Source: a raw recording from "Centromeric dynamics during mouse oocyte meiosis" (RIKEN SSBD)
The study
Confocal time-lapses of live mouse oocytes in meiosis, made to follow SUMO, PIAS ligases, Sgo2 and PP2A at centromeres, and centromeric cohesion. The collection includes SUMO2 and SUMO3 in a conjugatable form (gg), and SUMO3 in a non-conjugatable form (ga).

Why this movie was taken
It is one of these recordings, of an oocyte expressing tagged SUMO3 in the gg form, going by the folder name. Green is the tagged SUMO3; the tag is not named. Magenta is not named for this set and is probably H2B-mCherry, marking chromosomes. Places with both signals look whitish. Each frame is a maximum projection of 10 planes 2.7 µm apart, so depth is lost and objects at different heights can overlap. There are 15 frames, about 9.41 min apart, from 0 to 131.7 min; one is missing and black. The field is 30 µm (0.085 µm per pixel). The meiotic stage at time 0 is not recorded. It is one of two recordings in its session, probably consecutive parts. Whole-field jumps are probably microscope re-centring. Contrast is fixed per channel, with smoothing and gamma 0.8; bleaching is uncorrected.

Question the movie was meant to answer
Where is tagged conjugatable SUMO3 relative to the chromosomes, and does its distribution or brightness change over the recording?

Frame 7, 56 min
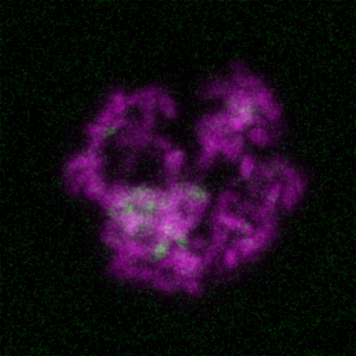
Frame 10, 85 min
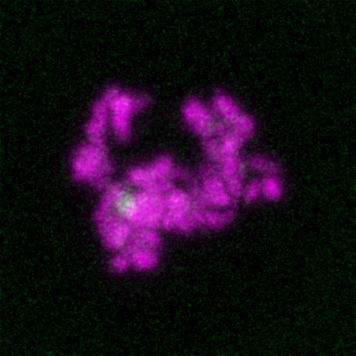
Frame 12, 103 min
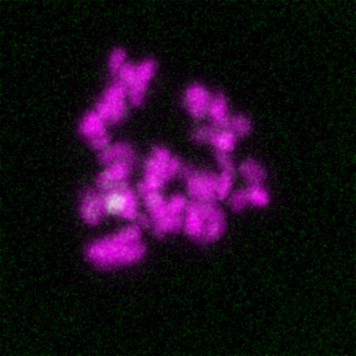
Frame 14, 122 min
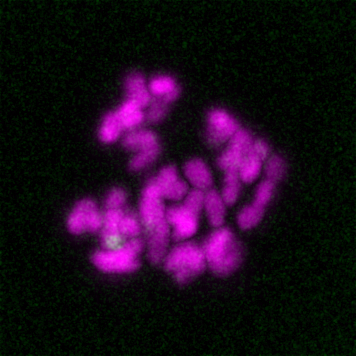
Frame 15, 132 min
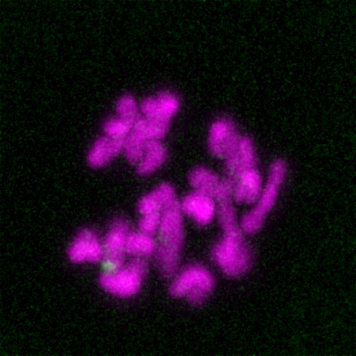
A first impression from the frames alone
A diffuse SUMO3 haze is replaced by one compact focus that outlasts nearly all other SUMO3. Seen: at 66 min SUMO3 forms a broad haze at one side of the former perinucleolar chromatin and sharper patches nearer the lower notch. By 85 min one focus dominates, and it narrows and persists to 132 min. Allowing for the group's shift, the focus lies nearer the earlier haze than the sharper chromatin-poor patch, so it may have condensed from the haze while the patch was lost. Inference: SUMO3-bearing nucleolar remnant material may have coalesced, or pericentromeres clustered. An aggregate of tagged protein remains possible. The frame between 66 and 85 min is missing, so the transition is unseen.

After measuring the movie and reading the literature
One SUMO3 spot outlasts chromosomal SUMO3, moving outward
In one mouse egg cell, after its nucleus broke down, tagged SUMO3 faded from the chromosomes faster than from one small round spot that moved outward, and three of four other recordings of conjugatable SUMO2 or SUMO3 show a compact spot lying off the chromosomes.

What could not be tested comes first. No nucleolar, centromere or spindle-pole marker exists, frame 9 is missing, and no oocyte is followed from focus to expelled body. Origin and composition are therefore open.

Seen in one oocyte: after nuclear breakdown, tagged SUMO3 on collapsed perinucleolar chromatin is a lobed haze at 56-66 min, and from 85 min one round focus dominates in 6 of 6 frames, z 38-57. Between 85 and 132 min its width falls from 1.53 to 0.93 um and its signal 1.7-fold, with a rise at 103 min, while SUMO3 on other chromatin falls 3.7-fold and H2B rises. Uniform bleaching would not do that. The focus moves from 4.1 to 7.7 um from the chromatin centroid and ends over a crevice between bivalents, still within the chromatin outline.

Other movies: a compact body off chromatin appears in 3 of 4 conjugatable recordings. In SUMO3gg L17 it goes from the chromosome edge to 3.8 um outside and fades within 26 min. L13 has a small one, and SUMO2gg L23 has one plus dots on chromosomes. L15 has none. Non-conjugatable L7, filmed through breakdown, has no focus by the detector that finds ours. One control cannot show dependence on conjugation.

Projection matters. Planes are 2.7 um apart, wider than the body, so movement between planes could change its width and brightness, including apparent shrinkage and L17's fading, which also happens about 1 um from the field edge. Overlap with chromatin may be at another depth. A focus hidden between planes at 66 min cannot be excluded. Bodies outside chromatin in projection are truly outside it in the imaged volume.

Against my reading: the main focus never leaves chromatin; it lies on H2B-dense pixels for four frames; L23's bound dots favour pericentromeres; L15 lacks a body; registration favours the haze (1.0 against 2.7 um) but errs by up to 1.1 um; main and a part-1 movie could be one oocyte.

I infer a separable SUMO-rich body (0.65): perinucleolar remnant, aggregate, or survivor of SUMO bodies present before breakdown, about equally likely. A chromosome-bound site is 0.25.

The source paper was not found. The nearest opened paper, PMC9194678, reports in fixed oocytes SUMO on the perinucleolar rim, nucleolar SUMO dots and SUMO around chromosomes after resumption. What remains new is the live time course and off-chromatin position.

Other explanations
Probabilities are exclusive and sum to 1 with the best explanation's three parts.
1) Clustered pericentromeres or another chromosome-bound SUMO site, 0.25. For: in frames 10-13 the focus is 0.5-0.9 um from an H2B maximum; L23 has several chromosome-associated SUMO2 spots, z 19-32; the literature places endogenous SUMO on the perinucleolar heterochromatin rim. Against: by 132 min the focus projects between bivalents at median H2B; bodies in L17, L13 and L23 are off chromatin.
2) Aggregate of tagged SUMO, 0.2. For: an expressed tag, variable between oocytes. Against: absent in ga L7 (one oocyte, expression not comparable); it shrinks rather than grows.
3) Survivor of H2B-poor SUMO3 bodies seen in frames 1-4 (red contrast about 0), 0.2. For: similar look; the brightest green spots in ga L7 mostly carry H2B. Against: not among the strongest spots at frame 5, and no continuous track.
4) MTOC, spindle-pole or other, 0.1. Outward movement fits; no tubulin marker, untested.
Artefact as the whole cause: noise, saturation and red leakage are excluded (L17 and L13 bodies sit where red is 1-4, L17 frame 1 excepted). Uniform bleaching does not give unequal loss. Projection and plane spacing could alter intensity and width, see report.

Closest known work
PMC9194678 (opened), the nearest: PML and SUMO in mouse oocytes. Same: SUMO on the heterochromatin rim of SN oocytes; dot-like SUMO with ATRX/DAXX in the nucleolus of maturing oocytes; PML with SUMO around chromosomes after meiotic resumption; no PML bodies. Differs: fixed stages; the passages read describe no single spot after breakdown and none leaving the chromosomes. Left as new: the time course and the off-chromatin position in live oocytes.
PMC11503394 (opened, passages): the karyosphere stays recognizable for some time after breakdown; no SUMO passage returned.
PMC4616058 (opened, passages): SENP3 loss lowers SUMO2/3 conjugates; no such spot in the passages read.
PMC8082495 (opened, passages): fibrillarin-GFP dots in SN oocytes; passages read do not follow them after breakdown.
PMC3322456 (tried, not in the collection). PMC4074068 (not opened): SUMO2/3 targets in mitosis.

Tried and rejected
Rejected: noise, saturation, red-to-green leakage; uniform bleaching. Disfavoured, not excluded: origin from the sharp patch (registration error about 1 um). Not used: automated tracks of L13 beyond frame 2 and L23 beyond frame 3, which jump between objects. Not possible: comparing brightness between movies (own scaling). Frame-edge detections were ignored. ga_1_L10 and the second SUMO2gg movie were not opened (limit of five). Dropped after checking: the claim that the L17 body certainly dissolves, and the claim of conjugation dependence.

